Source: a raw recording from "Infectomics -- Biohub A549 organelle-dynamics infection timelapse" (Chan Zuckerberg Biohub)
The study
Live A549 human lung adenocarcinoma cells carrying fluorescent reporters are filmed by light-sheet and label-free microscopy, with or without virus, as a collection on organelle dynamics during infection. With this marker there are 30 Zika virus fields (MOI 5, five wells) and 6 uninfected control fields (one well).

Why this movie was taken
It is one of the Zika virus fields, from well B2, not chosen for what it shows. Left: fluorescence, green = TOMM20 (mitochondria), magenta = pAL17 (viral infection reporter). The record does not describe how pAL17 works; from general knowledge, flavivirus sensors of this kind are anchored in the endoplasmic reticulum and move to the nucleus when cut by the viral protease. Right: label-free phase of the same field, one plane. There are 61 frames, 30 min apart, from 5 h to 35 h after infection (taking the archive's 'hours post perturbation' as the first frame); 0.227 µm per pixel. Fluorescence is a projection that may miss part of the cells' depth, shown at gamma 0.7 with fixed contrast; the brightest parts can saturate. Bleaching, drift and focus are uncorrected. Virus addition is not filmed.

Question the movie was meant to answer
Do the distribution and brightness of the viral reporter, the mitochondria and the cells' appearance change over this period, and if so when and in which cells?

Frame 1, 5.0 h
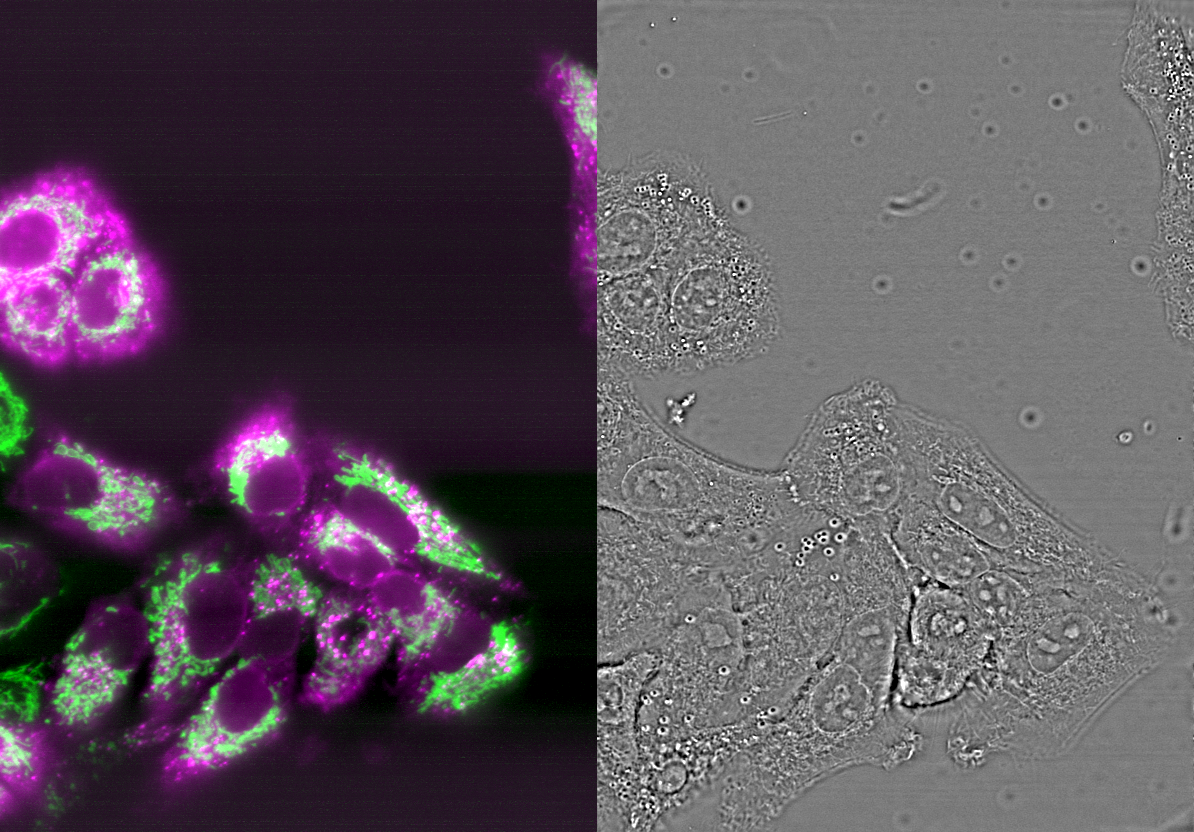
These A549 cells are lung epithelial cells growing as islands, and the experiment asks how they change as Zika virus takes over. From other work, Zika delivers a positive-strand RNA that is translated at the endoplasmic reticulum (ER) into a polyprotein, which viral NS2B-NS3 and host proteases cut apart; replication then remodels ER membranes. If pAL17 works like related sensors, protease activity would free it from the ER and send it into the nucleus. TOMM20, on the mitochondrial outer membrane, shows the organelles that supply energy and host antiviral MAVS signalling.

At 5 h the cells look intact: they lie flat and spread, with clear nuclear outlines, prominent nucleoli and thin lamellae at free edges. Most of the lower island keeps pAL17 in the cytoplasm and in perinuclear puncta, perhaps ER-derived aggregates or lysosomes, with nuclei only dimly filled. Expression varies widely, and a few cells at the left edge show TOMM20 with almost no pAL17, so they could hardly report infection. The upper cluster is brightest, including one strongly filled nucleus; high expression or overlying cytoplasm in the projection could explain this as well as early cleavage. Mitochondria form short tubules and networks, often gathered on one side of the nucleus. This is the baseline, with infection not yet demonstrable in any cell.

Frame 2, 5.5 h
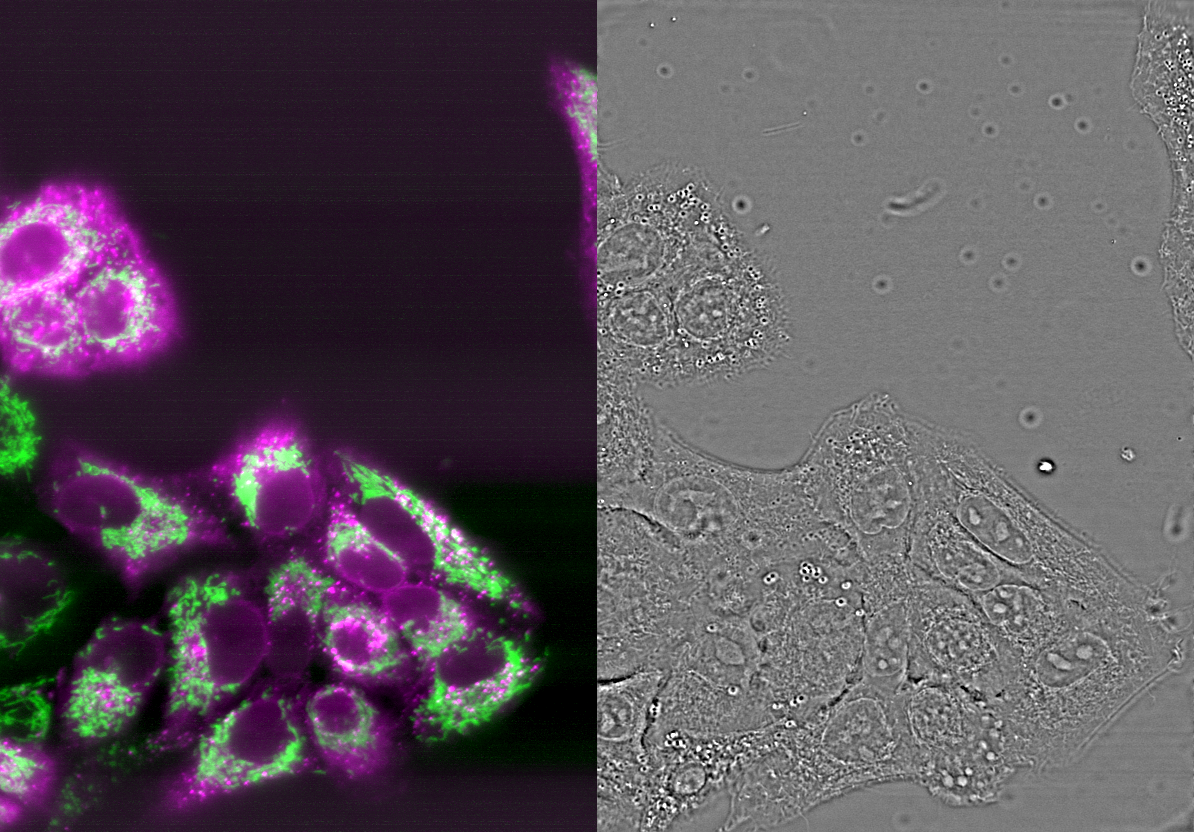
The cells are still behaving like a healthy, motile epithelium, and infection is not yet demonstrable. The lower island has crept sideways while particles on the substrate stayed put, so this is probably migration rather than drift. The clearest change is in the compact cell with raised, dark phase borders: two small round nuclei now lie there, each ringed by mitochondria, and the lower cell has spread into the notch at the island's free edge. These may be daughters of a recent division flattening back down, but a nuclear outline was already visible at 5.0 h and no chromosome separation was seen, so two overlapping cells moving apart is equally possible.

pAL17 remains cytoplasmic and punctate in most cells. The lower cell's nucleus looks moderately filled, but its compact shape and overlying cytoplasm could account for that. The brightest nucleus in the upper cluster has not intensified, which weakens the case for ongoing early cleavage there. Mitochondria keep their tubular, one-sided arrangement.

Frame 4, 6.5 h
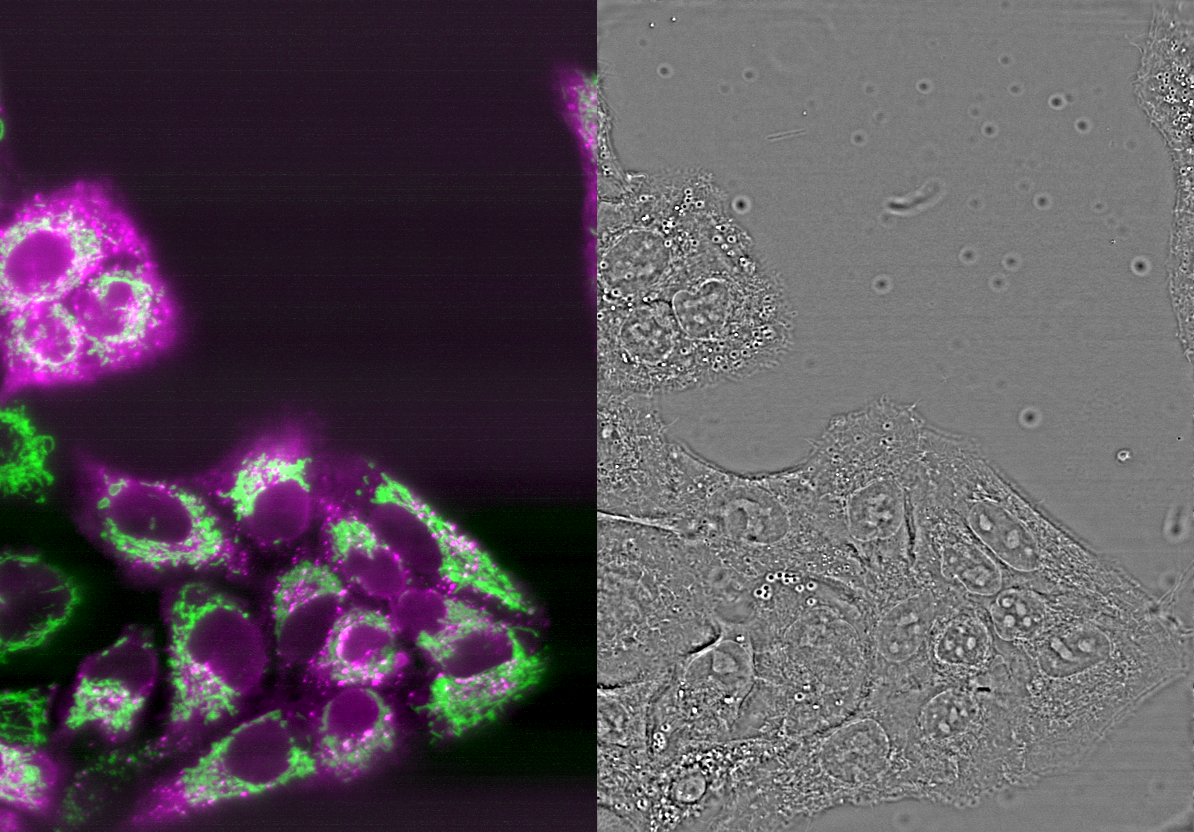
The cells are still remodelling like a migrating epithelium, with no stepwise movement of pAL17 into nuclei that would signal protease activity. The two compact neighbours keep spreading: their raised borders fade, the lower one extends a thin lamella where bright vesicles or blebs had been, and both small nuclei now show several discrete nucleoli. This makes recent division followed by early interphase more likely, though division itself was not seen and the focal plane may affect nucleolar visibility. The lower cell's nucleus remains moderately filled with pAL17, perhaps inherited or left from mixing during mitosis, so it is not yet evidence of infection.

In the leftmost pAL17-positive cell of the lower island, mitochondria move from a one-sided cluster to a tubular belt around much of the nucleus, with a few small loops. Microtubule-based transport during a change in polarity could explain this. Nearby, another cell has narrowed and developed raised, angular borders, suggesting contraction or partial detachment; mitotic rounding is not evident.

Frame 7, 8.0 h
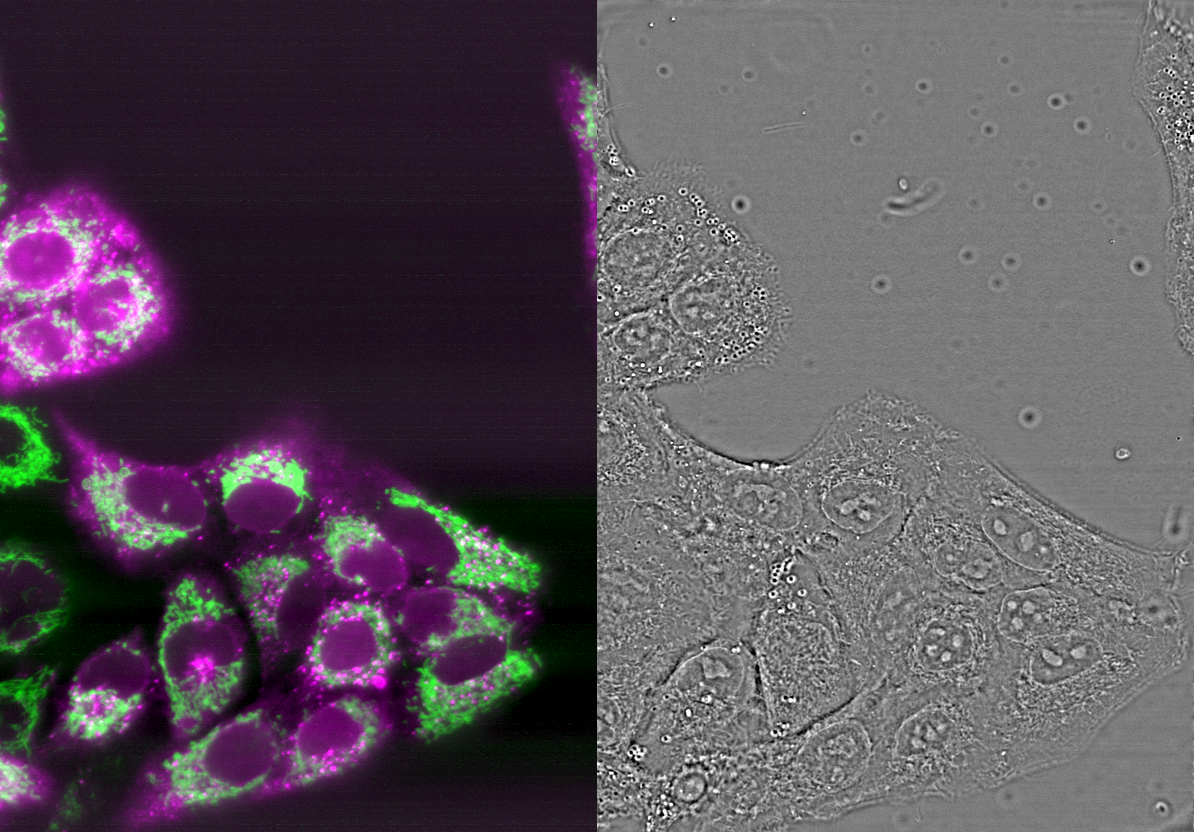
One cell in the lower-left part of the island is reorganising around a centre beside its nucleus, but no cell shows pAL17 clearly entering the nucleus. Scattered pAL17 puncta gather there from 7.0 h and form a bright radiating cluster by 8.0 h, while mitochondria divide between the cell's two ends and its phase borders sharpen as it narrows. Dynein-driven transport of ER-derived or lysosomal material toward the centrosome could explain this. Preparation for mitosis or early virus-induced ER remodelling are both possible; neither is shown, and the cluster lies beside or over the nucleus rather than filling it.

The two compact neighbours keep flattening. The upper one's nucleus widens as the bright puncta that had overlapped its edge move outward, so part of its earlier signal was cytoplasmic. Its smooth nuclear fill hardly changes, however, and it stays among the best-filled nuclei of the lower island; reporter kept from a recent division or high expression could explain a steady level. The leftmost pAL17-positive cell regathers its mitochondria on one side of the nucleus, so their belt was a passing arrangement. The upper cluster's nuclei have not brightened.

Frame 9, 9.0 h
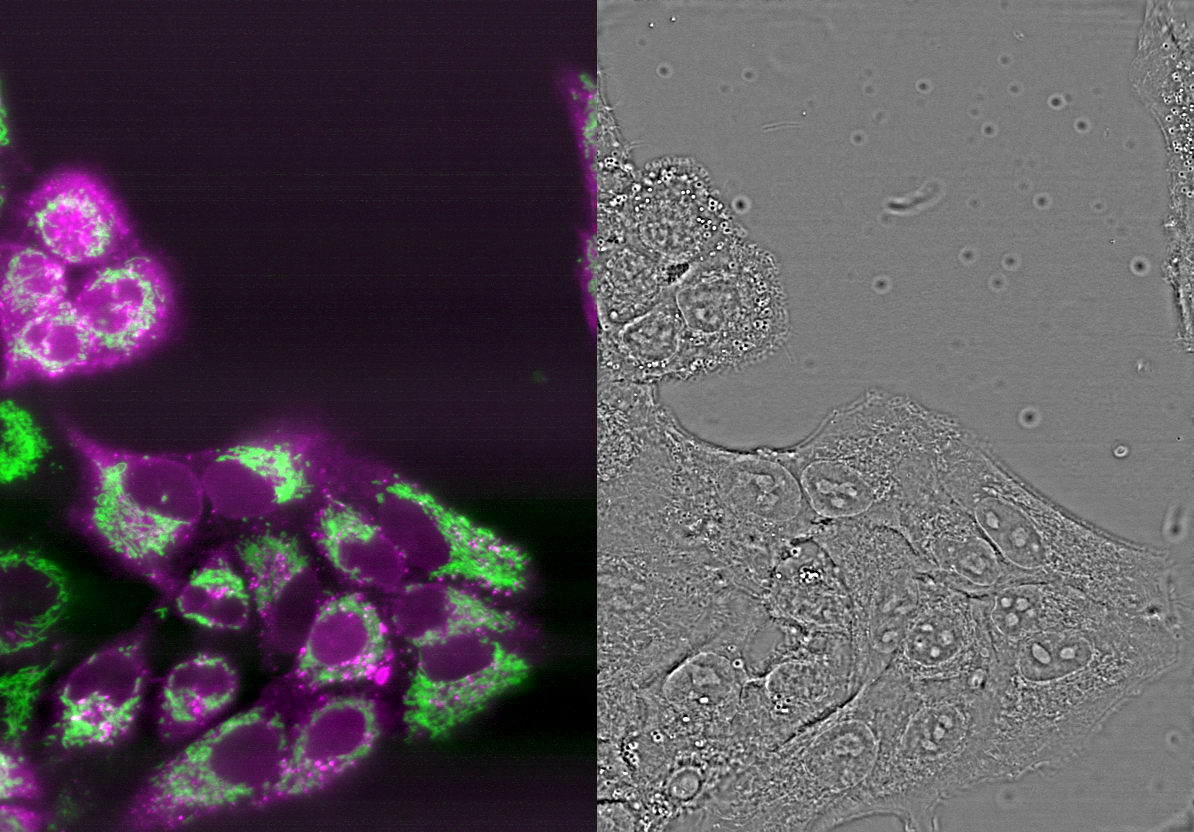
Two cells divide within this hour, so the culture is still cycling. The narrow cell with the radiating pAL17 cluster becomes a pair of rounded daughters by 8.5 h, which have flattened and separated by 9.0 h, each with mitochondria and pAL17 puncta. Its earlier gathering of puncta now fits centrosome-directed transport before mitosis better than viral ER remodelling.

In the upper cluster, the cell with the brightest nucleus rounds up at 8.5 h, trailing pAL17-bearing retraction fibres, its mitochondria short and scattered. By 9.0 h two smaller cells occupy its place, their mitochondria re-forming around the nuclei. The outer daughter has strong, clumpy pAL17 over its nuclear region. Nuclear envelope breakdown probably let reporter mix there, and the cell is still thick, so this does not show protease cleavage.

Non-dividing cells show no stepwise nuclear pAL17 gain; infection remains undemonstrated.

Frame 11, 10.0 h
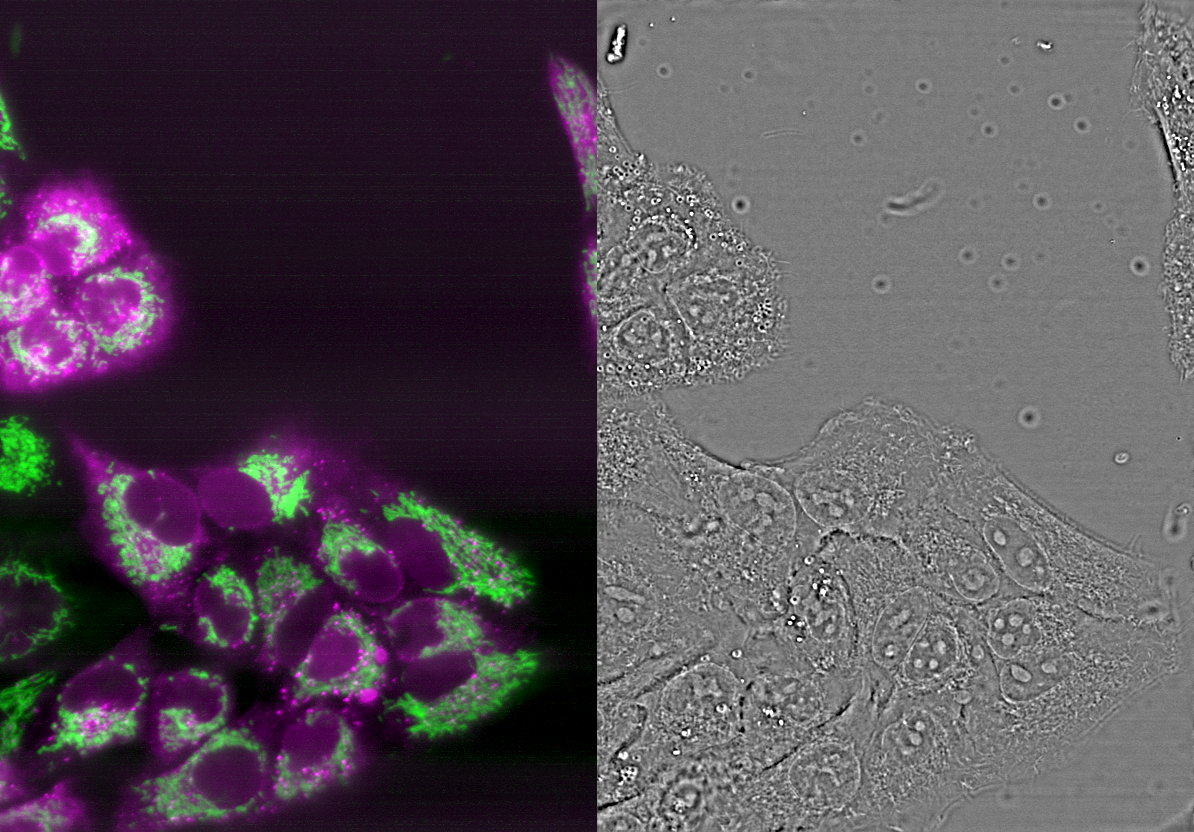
The recently divided cells are re-entering interphase, and their behaviour explains most of the change without invoking infection. In the lower-left pair, the nuclei enlarge and the mitochondria, which had partly encircled them, gather into a tubular mass on one side of each nucleus. The bright pAL17 clusters loosen into smaller puncta, as microtubule transport resumes from a new centrosome. In the upper cluster, the outer daughter loses the clumpy pAL17 over its nucleus, shows discrete nucleoli, and collects its mitochondria into a crescent. That reversal fits post-mitotic reorganisation and flattening better than cleaved reporter accumulating. Its sister's nucleus is smoothly filled, which could be reporter retained through division.

The leftmost pAL17-positive island cell shows a fine pAL17 nuclear rim, consistent with ER and nuclear-envelope anchoring. It still carries the small TOMM20 rings it has shown since about 6.5 h, one or two at a time at the edge of an otherwise tubular network. Such loops can accompany stress, but here they are few and are present without any nuclear pAL17 gain. No non-dividing cell shows stepwise nuclear pAL17 gain.

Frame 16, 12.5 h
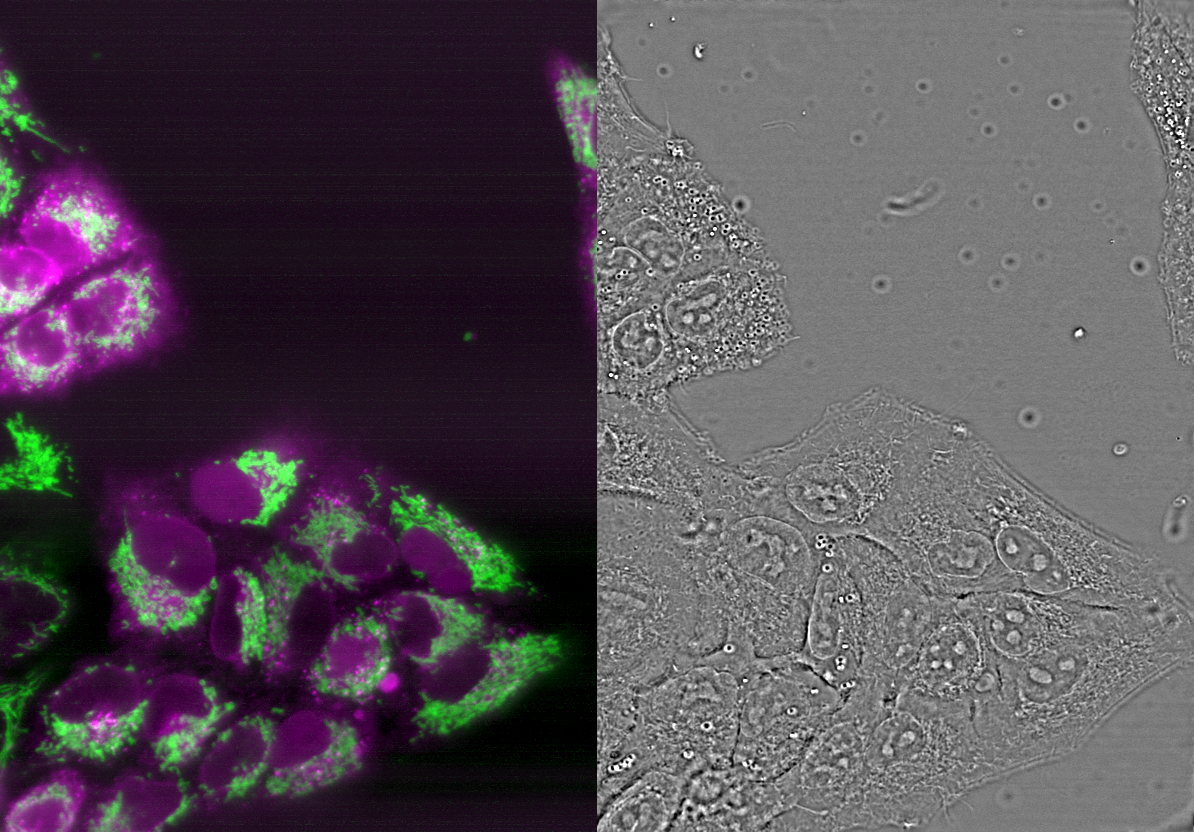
The island is still proliferating, with no clear sign of infection. A large cell at its lower edge contracts into a raised, bright-bordered shape at 11.0 h, and two smaller cells occupy its place by 11.5 h, each regathering mitochondria beside its nucleus by 12.5 h. This is probably another division, though chromosome separation was not seen.

The cell at the lower left, beside the 8.5 h daughters, concentrates its pAL17 in a compact cluster among the mitochondria. Endolysosomal or ER-derived material held near the centrosome could explain this; a viral replication site is possible but unsupported. The upper of those daughters narrows between its neighbours, its nucleus elongating and its mitochondria packing along one side, probably through crowding. The leftmost pAL17-positive cell retracts its pointed protrusion while its nucleus broadens, consistent with interphase growth or flattening.

In the upper cluster, a pAL17-poor cleft opens between cells, and the inner sister's nucleus stays strongly filled. The topmost island cell's nucleus brightens gradually, by about a third since 10.0 h, without dividing. That is a first hint of reporter moving inward, but cell shape could contribute. Other nuclei show no comparable gain.

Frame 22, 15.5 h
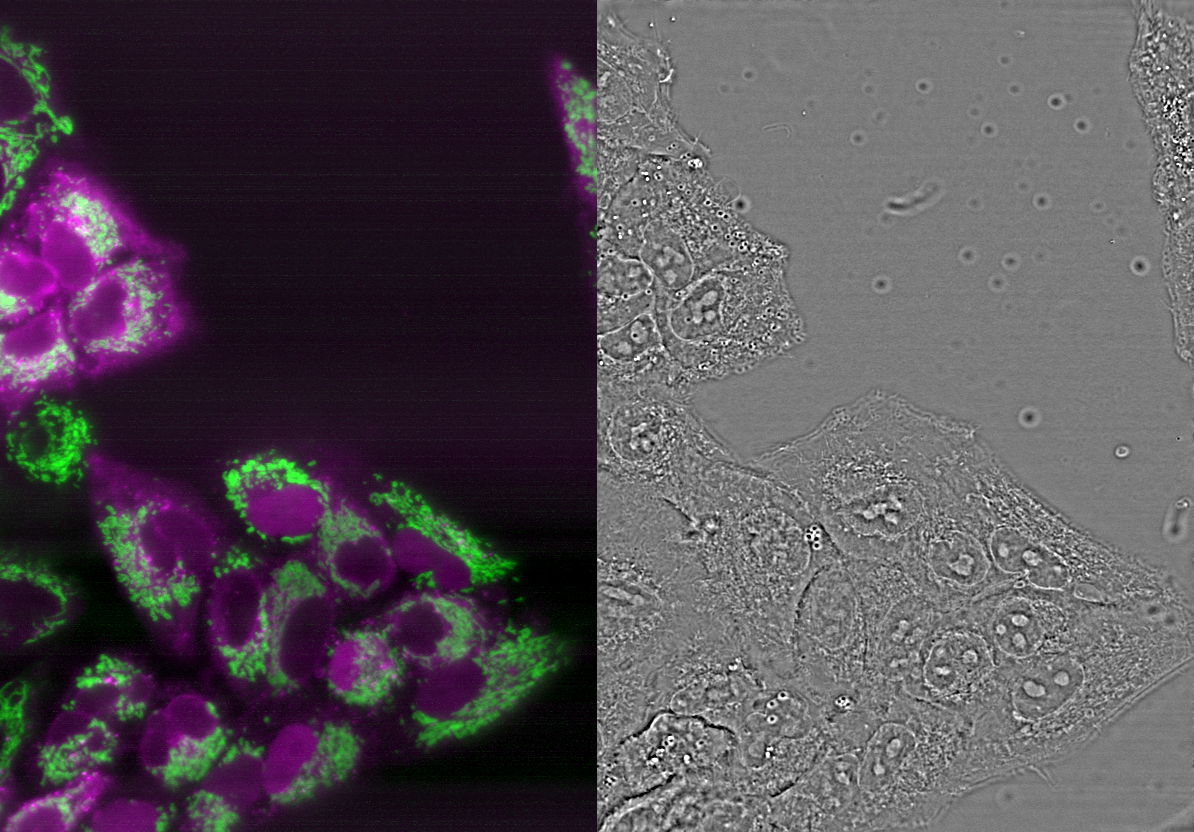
The lower-left cell divides, and its pAL17 cluster shows where that material sits. The single cluster stretches beside the nucleus by 13.5 h and splits to opposite nuclear sides by 14.0 h. The cell is round at 14.5 h, and by 15.0 h two daughters are present, spreading by 15.5 h. This matches centrosomes separating with reporter-bearing ER or endolysosomal material held around them, and weakens the replication-site idea raised at 12.5 h.

The pAL17-poor cell between the islands rounds at 14.0 h, then flattens with mitochondria encircling its nucleus, perhaps after mitosis with a sister out of view.

The two compact neighbours, undivided since about 5.5 h, now gain nuclear pAL17: the lower one by about half and the upper one by about a third between 12.5 and 15.5 h, while the field as a whole fades. Their mitochondria lie increasingly to one side of the nucleus. Protease cleavage could begin this way, as mitotic mixing cannot explain it, though nuclear compaction may add signal. In the leftmost pAL17-positive cell, nuclear signal rises from 13.5 to 15.0 h but drops by more than half at 15.5 h as the cell elongates, so that gain is not sustained. The narrowed central cell widens again, so its squeeze was temporary. The topmost island cell's mitochondria shift into an outward-facing cap of shorter pieces, while its nucleus stays filled. Infection remains unproven.

